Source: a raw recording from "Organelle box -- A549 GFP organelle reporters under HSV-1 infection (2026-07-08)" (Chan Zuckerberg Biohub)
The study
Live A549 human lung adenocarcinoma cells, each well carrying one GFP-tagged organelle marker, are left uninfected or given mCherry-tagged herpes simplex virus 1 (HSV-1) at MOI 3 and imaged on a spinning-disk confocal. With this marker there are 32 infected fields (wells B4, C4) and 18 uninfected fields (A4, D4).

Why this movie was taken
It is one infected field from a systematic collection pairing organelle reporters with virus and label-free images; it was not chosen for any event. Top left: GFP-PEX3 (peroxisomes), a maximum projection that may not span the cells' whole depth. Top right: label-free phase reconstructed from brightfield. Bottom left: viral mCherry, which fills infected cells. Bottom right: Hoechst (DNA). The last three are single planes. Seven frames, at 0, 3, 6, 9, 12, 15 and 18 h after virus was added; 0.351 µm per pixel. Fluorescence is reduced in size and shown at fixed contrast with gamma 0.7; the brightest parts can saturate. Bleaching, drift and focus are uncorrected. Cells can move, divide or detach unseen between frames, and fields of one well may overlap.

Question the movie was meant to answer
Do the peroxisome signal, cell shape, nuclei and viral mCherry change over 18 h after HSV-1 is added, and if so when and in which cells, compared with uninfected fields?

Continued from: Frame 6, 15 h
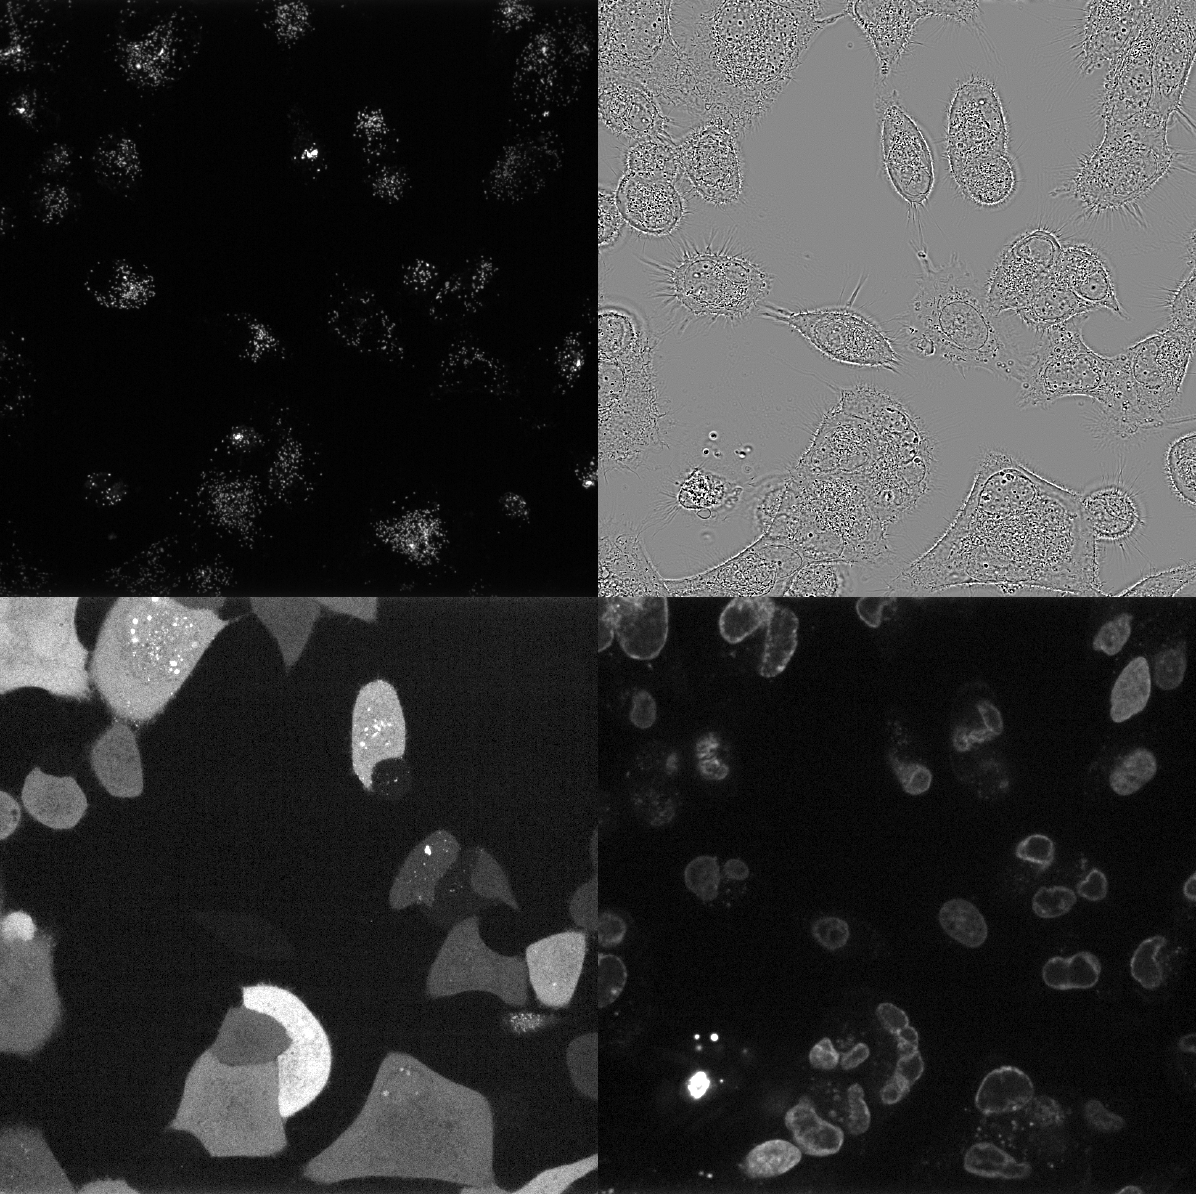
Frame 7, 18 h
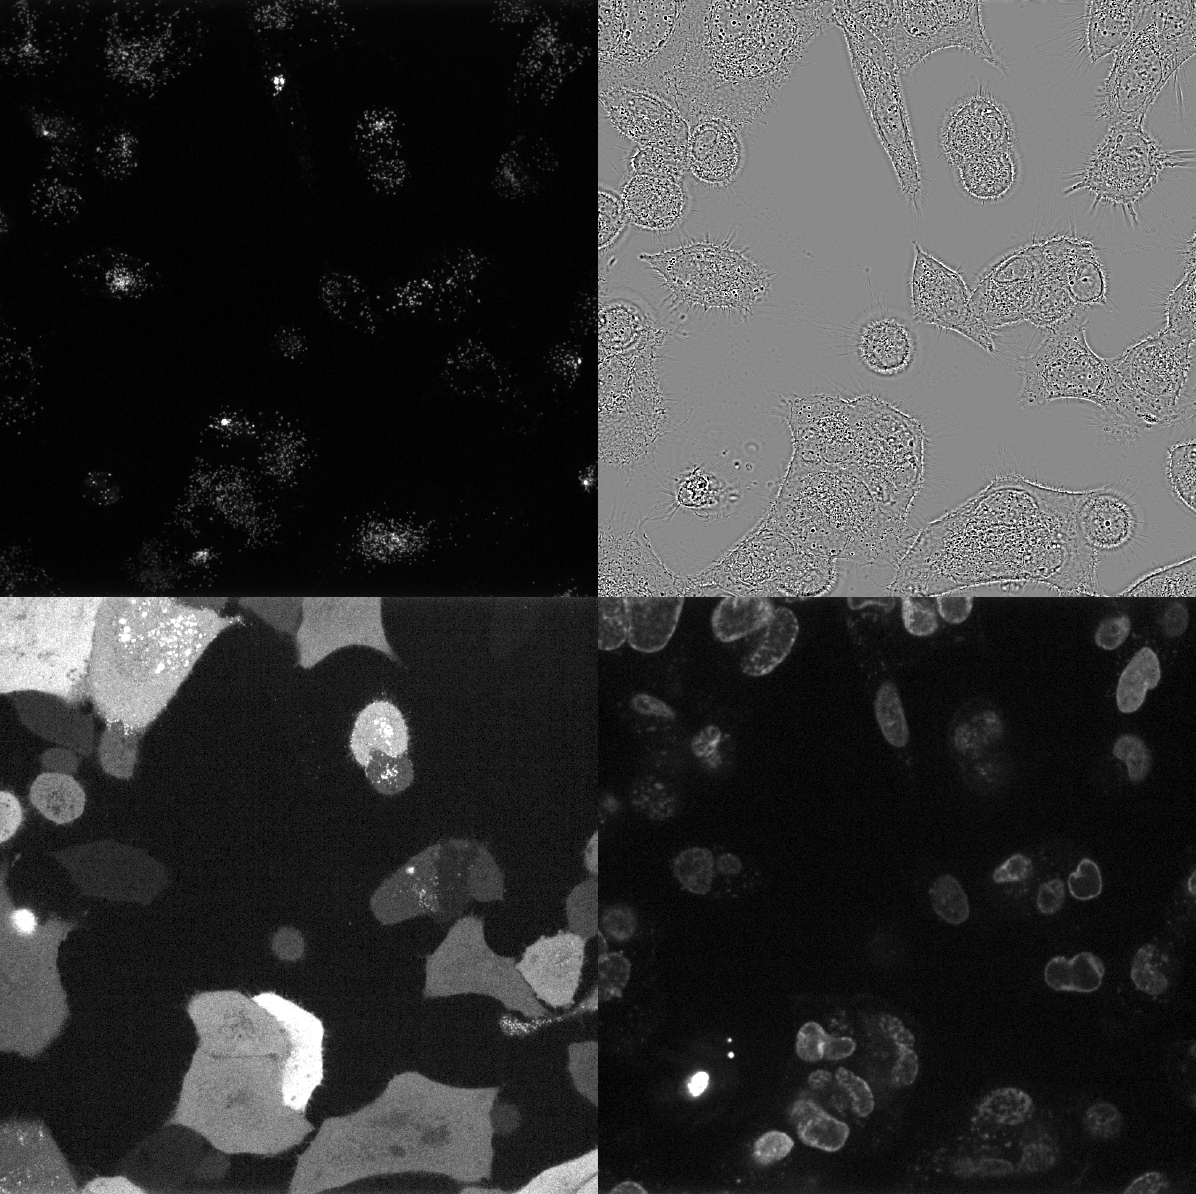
HSV-1 expression has reached more of the slow cells, but not all. The spiky, spread cell that was negative at 15 h is now faintly mCherry-positive yet keeps an evenly filled nucleus, so chromatin margination probably follows reporter onset. The dim partner in the oval pair has brightened and gained more puncta. Below the gap, two neighbours now match in mCherry, but a border still separates them, so convergence need not mean fusion.

The spindle that was faint at the gap's lower edge appears to have rounded into a sphere as its mCherry rose, with its nucleus out of focus, consistent with late rounding. Several rimmed nuclei now look mottled, perhaps from further chromatin reorganisation or a changed focal plane. At least four cells remain negative with filled nuclei, including the once-blebbing cell, now a long spindle. They may be late, uninfected or blocked before reporter expression.

PEX3 tightens in the newly positive spiky cell but is sparse and dim in the rounded cell, while tight clusters persist in both negative and positive cells. Total PEX3 signal is now about 60% below its 0 h level. Uninfected fields, by contrast, keep most or all of theirs and close their gaps completely, so PEX3 loss and retreat accompany infection of the culture, even though neither tracks mCherry cell by cell.

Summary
HSV-1 expresses its genes and replicates its DNA in the nucleus while remodelling the host cell. At 0–3 h, the A549 cells were spread, motile and still dividing, with scattered or perinuclear PEX3-marked peroxisomes. By 6 h several cells had contracted, before viral mCherry was detectable. At 9 h a subset crossed detection, at least one positive nucleus already had chromatin thinned to rims, consistent with replication compartments pushing it outward, and cell-free area had doubled to about 22%. From 12 to 18 h, early expressers brightened, slower cells joined at staggered times, and rimmed nuclei became common. Differences in delivered genomes or cell state could explain the stagger; so could second-round infection of the latest cells. The monolayer became isolated, often rounded or spiky cells, although some positive cells stayed broad and flat. At least four cells remained mCherry-negative at 18 h. Peroxisomes stayed punctate, but total PEX3 signal fell by more than half by 12 h.

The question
Largely answered for the population, less so cell by cell. Viral mCherry changes clearly: absent through 6 h, present in a subset at 9 h and in most cells by 15–18 h. Nuclear rims appear mainly in positive cells from 9 h and are plainest at 15 h, while uninfected nuclei mostly stay filled. Shape changes from 6 h: cell-free area rises from about 12 to 37%, whereas all three uninfected fields examined closed their gaps or stayed confluent, so the retreat is linked to infection of the culture. Contraction also affects mCherry-negative cells and is sometimes reversible, so reporter onset does not time it. Total PEX3 signal falls by 53–60% in this and two other infected fields. Uninfected fields in focus at 0 h changed by only −15 to +4%, and the third rose after 3 h, so bleaching alone cannot explain the loss. PEX3 also becomes more concentrated in infected fields, partly because cells shrink. Within cells, neither loss nor clustering follows mCherry closely, and thickened cells may exceed the imaged depth.

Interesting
1. PEX3 signal drops mostly before most cells express mCherry strongly, whereas HSV-1 is reported to raise peroxisome biogenesis (PMC9366835). The fall could reflect reduced reporter synthesis, peroxisome loss or missed depth; the spindle cell that stays negative instead packs PEX3 into a few intense clumps, perhaps centrosomal or in pexophagy, which excess PEX3 can induce (PMC8147788). The decline is clear, its cause is not. Test with full-depth stacks, endogenous PMP70 or catalase, and LC3 and centrosome staining across PEX3 levels.

2. mCherry puncta accumulate in some positive cells, and the oval pair's dim partner shows a few at 15 h and more at 18 h. They could be lysosomal reporter, aggregates or material taken up from its neighbour. The gain is fairly certain, transfer is a guess. Test with LAMP1 and capsid labels, faster imaging and mixed cultures of differently labelled cells.

3. One cell fragments its chromatin from 12 h without detectable mCherry. It could be a bystander death or an infection aborted before reporter expression. Apoptosis is likely, its link to virus uncertain. Test with a caspase reporter, ICP4 staining, viral-genome FISH and death rates in uninfected wells.

